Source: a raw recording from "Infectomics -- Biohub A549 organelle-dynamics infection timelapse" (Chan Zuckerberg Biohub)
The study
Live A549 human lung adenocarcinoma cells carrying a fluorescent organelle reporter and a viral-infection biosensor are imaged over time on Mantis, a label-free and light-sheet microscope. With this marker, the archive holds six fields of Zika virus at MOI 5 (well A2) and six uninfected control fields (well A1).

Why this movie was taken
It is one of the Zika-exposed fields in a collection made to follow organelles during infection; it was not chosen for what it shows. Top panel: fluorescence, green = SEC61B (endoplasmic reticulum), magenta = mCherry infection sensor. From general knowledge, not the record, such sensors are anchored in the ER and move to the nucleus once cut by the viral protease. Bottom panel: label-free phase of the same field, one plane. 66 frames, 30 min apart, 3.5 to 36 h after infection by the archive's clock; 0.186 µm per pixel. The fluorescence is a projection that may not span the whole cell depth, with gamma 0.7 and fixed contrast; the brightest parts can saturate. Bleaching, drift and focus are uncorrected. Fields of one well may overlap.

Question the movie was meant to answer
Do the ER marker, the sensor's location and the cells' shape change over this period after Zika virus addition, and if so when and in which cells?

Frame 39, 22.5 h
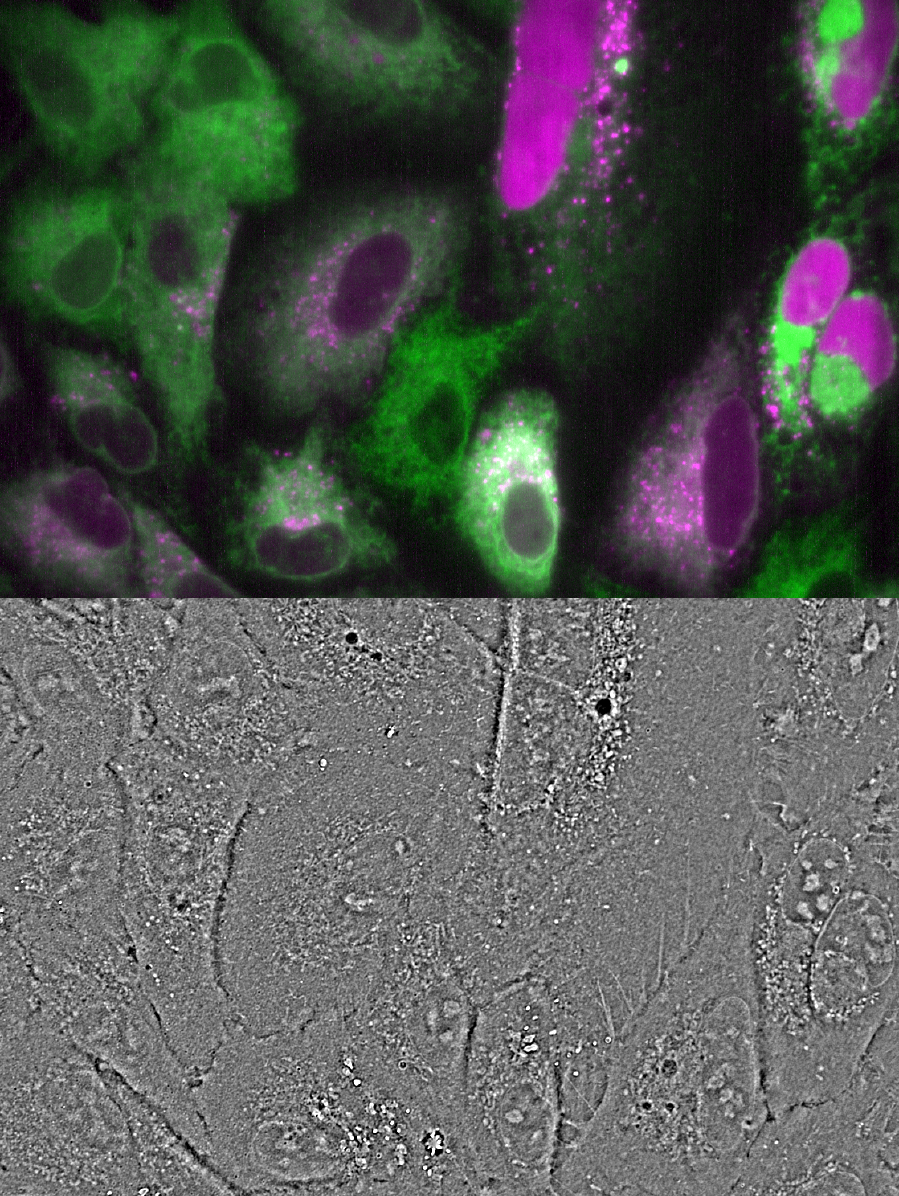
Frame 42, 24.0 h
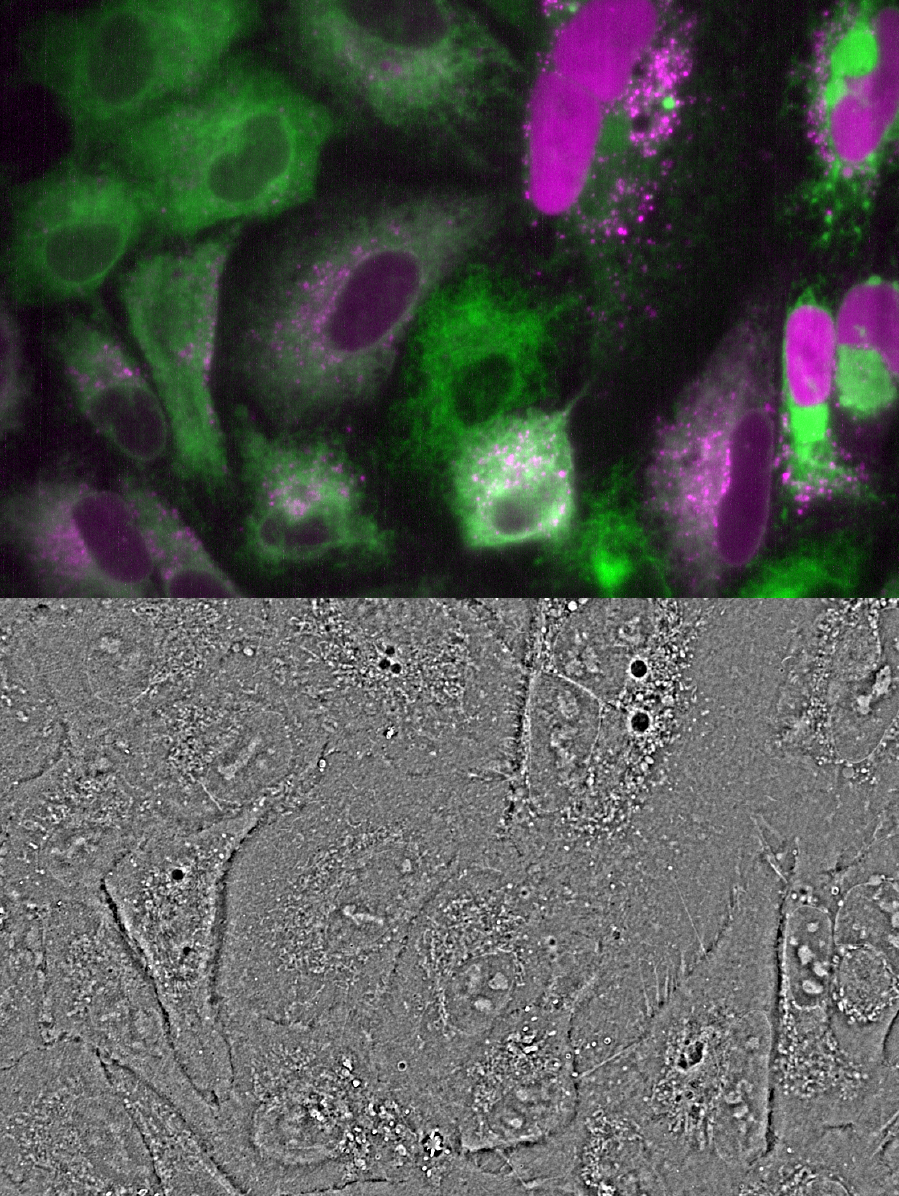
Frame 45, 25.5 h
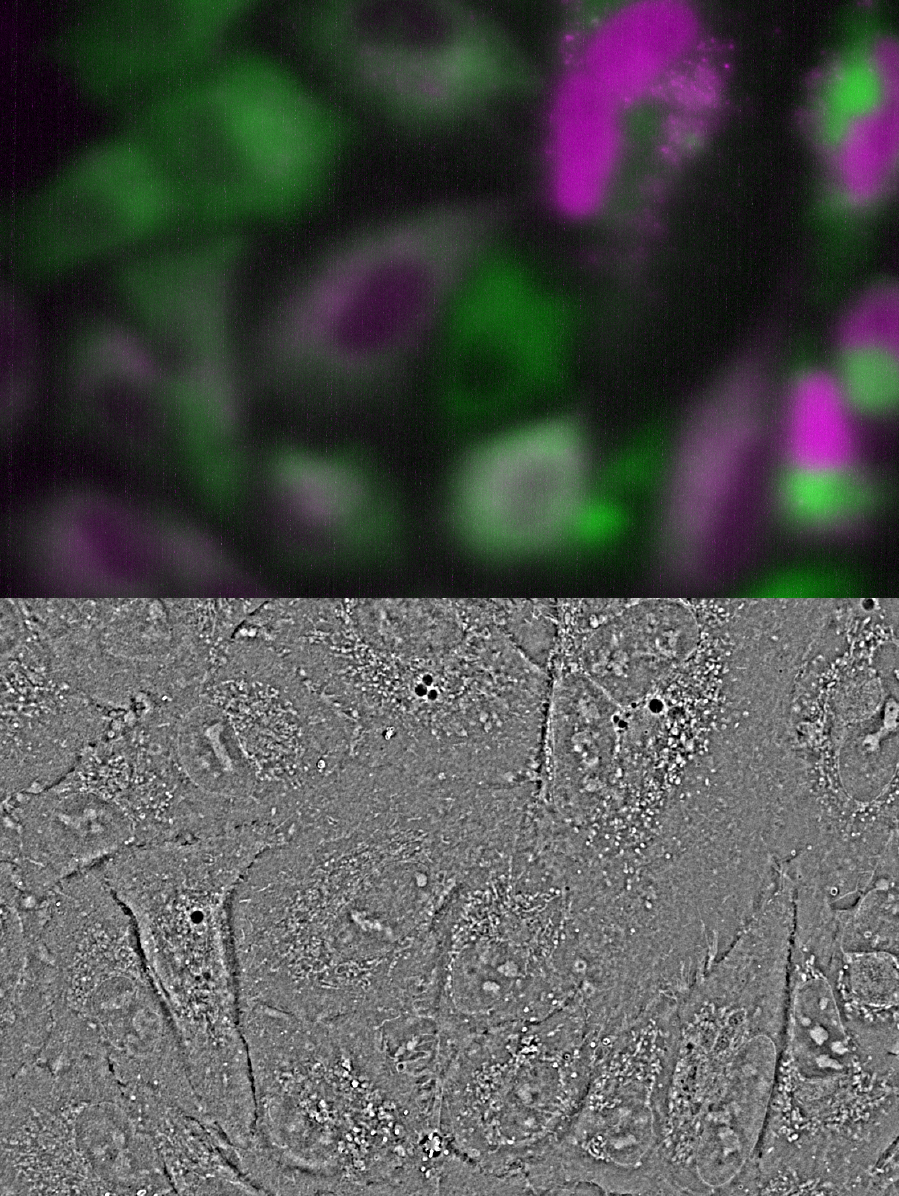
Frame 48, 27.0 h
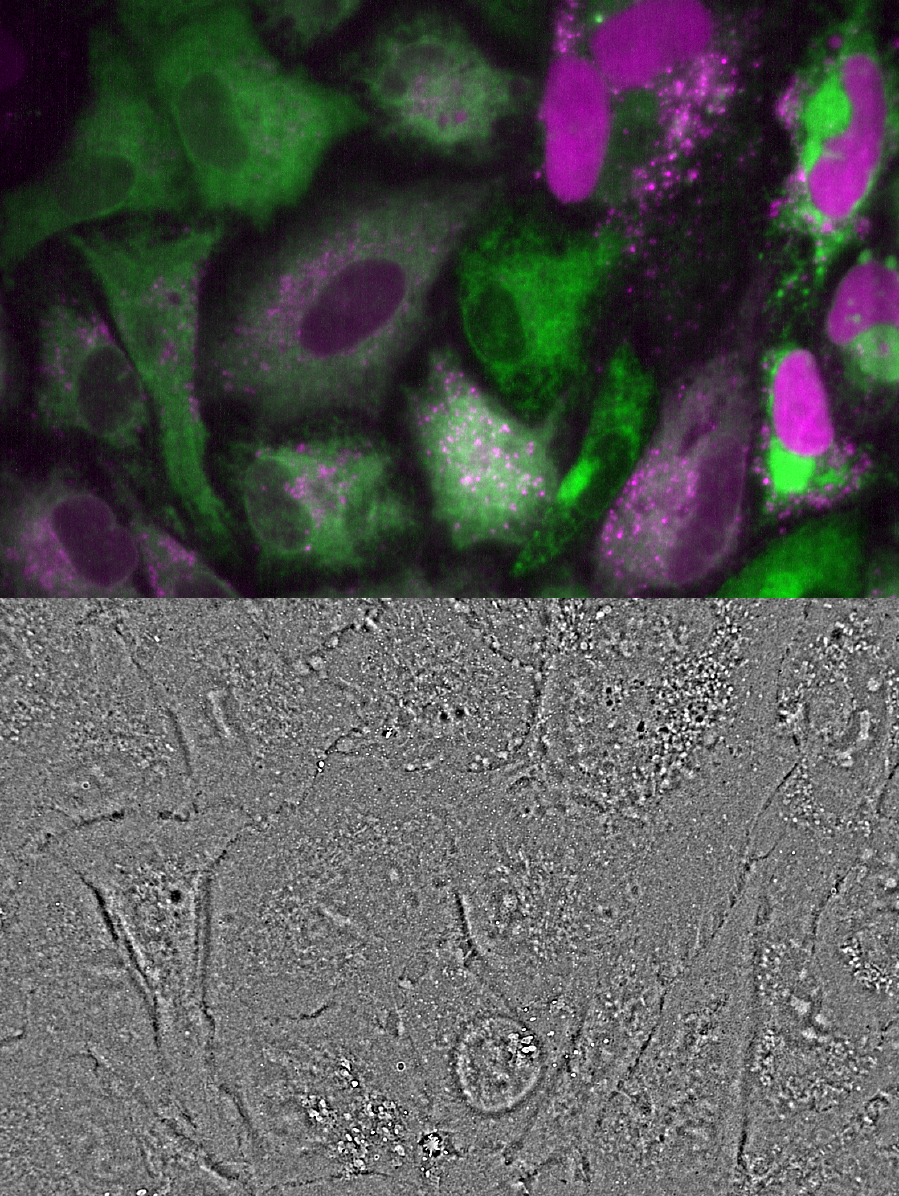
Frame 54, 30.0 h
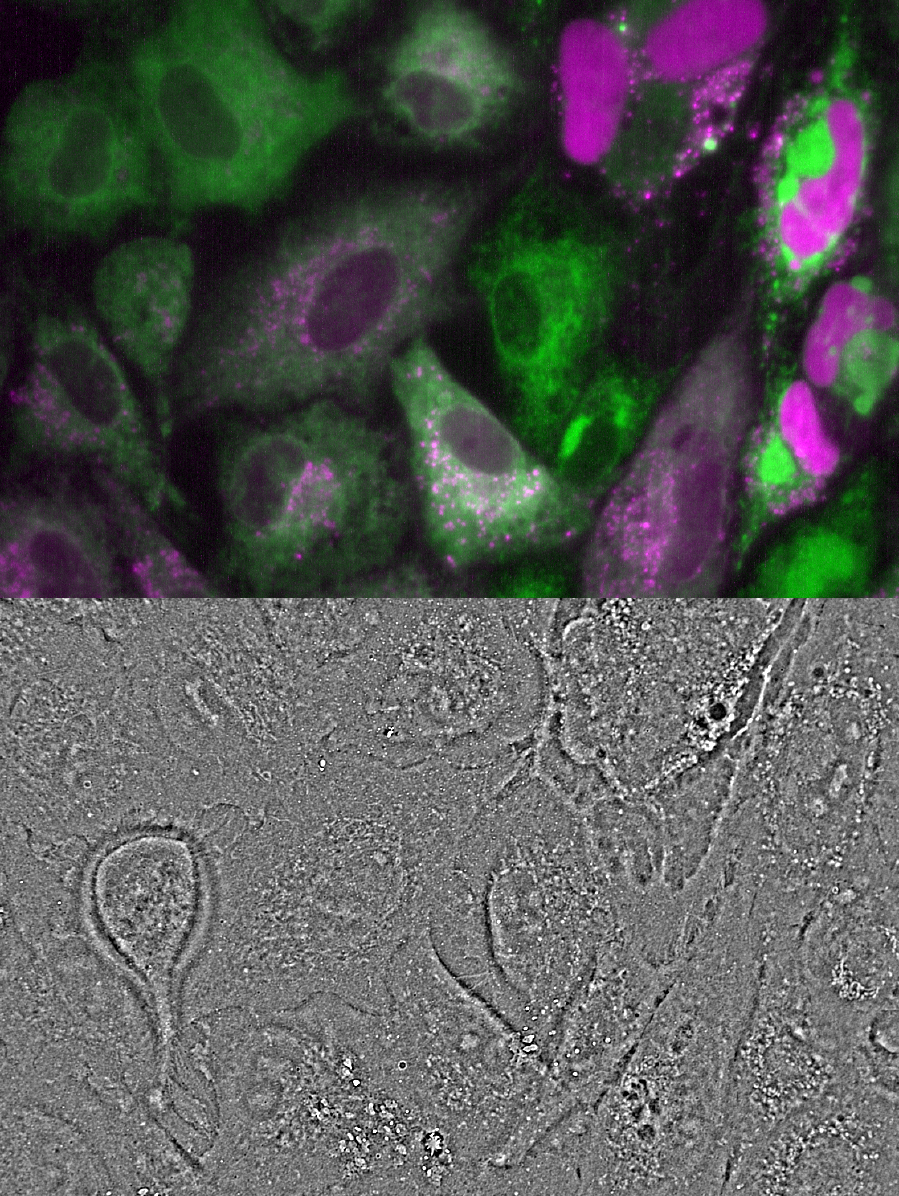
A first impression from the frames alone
A juxtanuclear SEC61B zone that excludes vesicles, in the cell said to lack ER condensation. Seen: from about 22.5 h, and clearly at 26.5-31 h, a dim, smooth SEC61B patch lies against the nuclei. mCherry vesicles line its edge but rarely enter it, and the nuclei splay around it. The notes say this cell's ER stays thin and spread. Established: Zika replication compartments form beside the nucleus and can deform it. Inference: the cell may have a replication compartment that looks faint only because it expresses little SEC61B. ER condensation and sensor release would then be coupled in more cells than the summary allows. A thick region of ordinary ER, or a centrosome/Golgi area, could look similar.

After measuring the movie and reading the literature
A likely Zika compartment forms in a two-nucleus cell
In one large two-nucleus cell whose infection sensor had already moved to the nuclei, a patch of endoplasmic reticulum gathered beside the nuclei and grew, as known Zika replication compartments do, though no viral stain confirms it and the patch only partly keeps vesicles out.

Tests that are missing or went against this come first. There is no dsRNA, NS3, Golgi or centrosome stain, so viral identity is inferred. The reader's own test, juxtanuclear over peripheral SEC61B, is 3.7-7.3 before 18 h and 4.5-10.1 after 20 h: not decisive. The idea that the zone is faint because the cell expresses little SEC61B is not supported: at 5.5 h its perinuclear signal (0.305) exceeded four other spots sampled in the field, though bleed-through or thickness may contribute.

What is seen, in one cell. The sensor starts entering the nuclei at about 11-13 h. From 18 to 20 h an ER streak draws up to the tip of the lower nucleus, slides along its flank as a lens by 22.5 h and then fills the crook between the nuclei. Its area grows from 34 to about 160 µm².

Vesicle exclusion is partial. Puncta are fewer inside than in the ring in 9 of 9 late frames, yet random shifts of the outline show this to be exceptional only at 22.5 h (1 of 9), and a circular ROI reversed it at 25 h. Phase is smoother than the ring in 9 of 9 frames but beyond the shifts in 2 of 9. SEC61B smoothness is clear at 22.5-24 h and then overlaps the early range. Thus 'smooth and vesicle-free' fits the young lens better than the later patch.

Other movies. By eye, 17 of 26 released cells in three other Zika fields have a clear zone; two uninfected fields have none and no nuclear sensor. The automated correlation is weaker: negative in 10 of 18 released, 1 of 9 unreleased and 0 of 8 uninfected nuclei. Zones therefore accompany release in a majority of cells counted, not all, in one infected well.

Could the imaging have made it? A projection can brighten a thick region, and some haze was added at 18.5 h. It cannot easily produce a streak that moves to one nucleus over hours while a neighbour changes little. Frame 45 is defocused and was not used. The zone is unsaturated. Bleed-through is unlikely for the lens (green with little mCherry) but does affect rim dots.

The best reading is a Zika replication compartment (about 78%). Nearest known is PMC10754076, which already shows ER clusters converging into 50-300 µm² perinuclear Zika compartments from 16 h; PMC9640912 links sensor release to perinuclear ER in dengue. What is left is one binucleate example and a caution: lack of a bright ER mass is not proof that no compartment formed. Whether it pushes the nuclei apart is untested.

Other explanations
Ordinary thick ER, including thickening as the cell retracts: about 10%. For: perinuclear/peripheral ratio was already high early; smoothness and exclusion measures overlap the early range. Against: the zone forms by a moving streak at 18-22 h, before the obvious retraction at about 28-30 h.
Golgi/centrosome area as the primary structure: about 8%. For: position in the crook. Against: SEC61B is enriched and the area reaches 165 µm². A centrosome inside a Zika viroplasm is expected (PMC8699624, PMC13517270), so this is not exclusive.
Stress or dying-cell ER aggregate: about 3%. Against: cell persists over 10 h after onset.
Projection, focus or display artefact: about 1%. See full report.

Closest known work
NEAREST, PMC10754076 (opened): live ER imaging of Zika-infected HeLa cells; ER clusters move to and converge at the nucleus into 50-300 µm² main compartments with NS proteins and dsRNA, rising from 16 hpi. Same: timing, inward movement, size, thinner ER elsewhere. Differs: no sensor, vesicle exclusion or binucleate cell in the passages read. 
PMC9640912 (opened, passages): cleavable ER-anchored reporter plus ER marker, live dengue; nuclear release from about 8 h, correlated with perinuclear ER increase. Same: sensor-ER coupling. Differs: virus; whole perinuclear intensity. 
PMC8699624 (opened, passages) and PMC13517270 (opened, passages): toroidal Zika viroplasm beside the nucleus, around the centrosome, Golgi dispersed at its surface or core. Differs: mainly stains, no sensor timing in the passages read. 
PMC8435300 (not opened, abstract): Zika factories of deranged ER by EM. 
Left as new: only the binucleate case, and the caution on scoring faint zones.

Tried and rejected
Zone/peripheral ratio: overlaps before and after. SEC61B-vesicle correlation: in hand-picked cells it separated 6 of 6 released (negative) from 9 of 9 unreleased or uninfected (positive), but automated selection gave only 10 of 18 released negative, so the hand-picked result was too clean and is not relied on; several cells with an obvious zone score positive, so the metric also misses visible cases. Random-shift test: clear for puncta at 22.5 h only. Nuclear angle: not measurable. 'Low SEC61B expression' as the reason for faintness: not supported at 5.5 h. Two of four listed control fields were opened; the fifth and last opening was used.

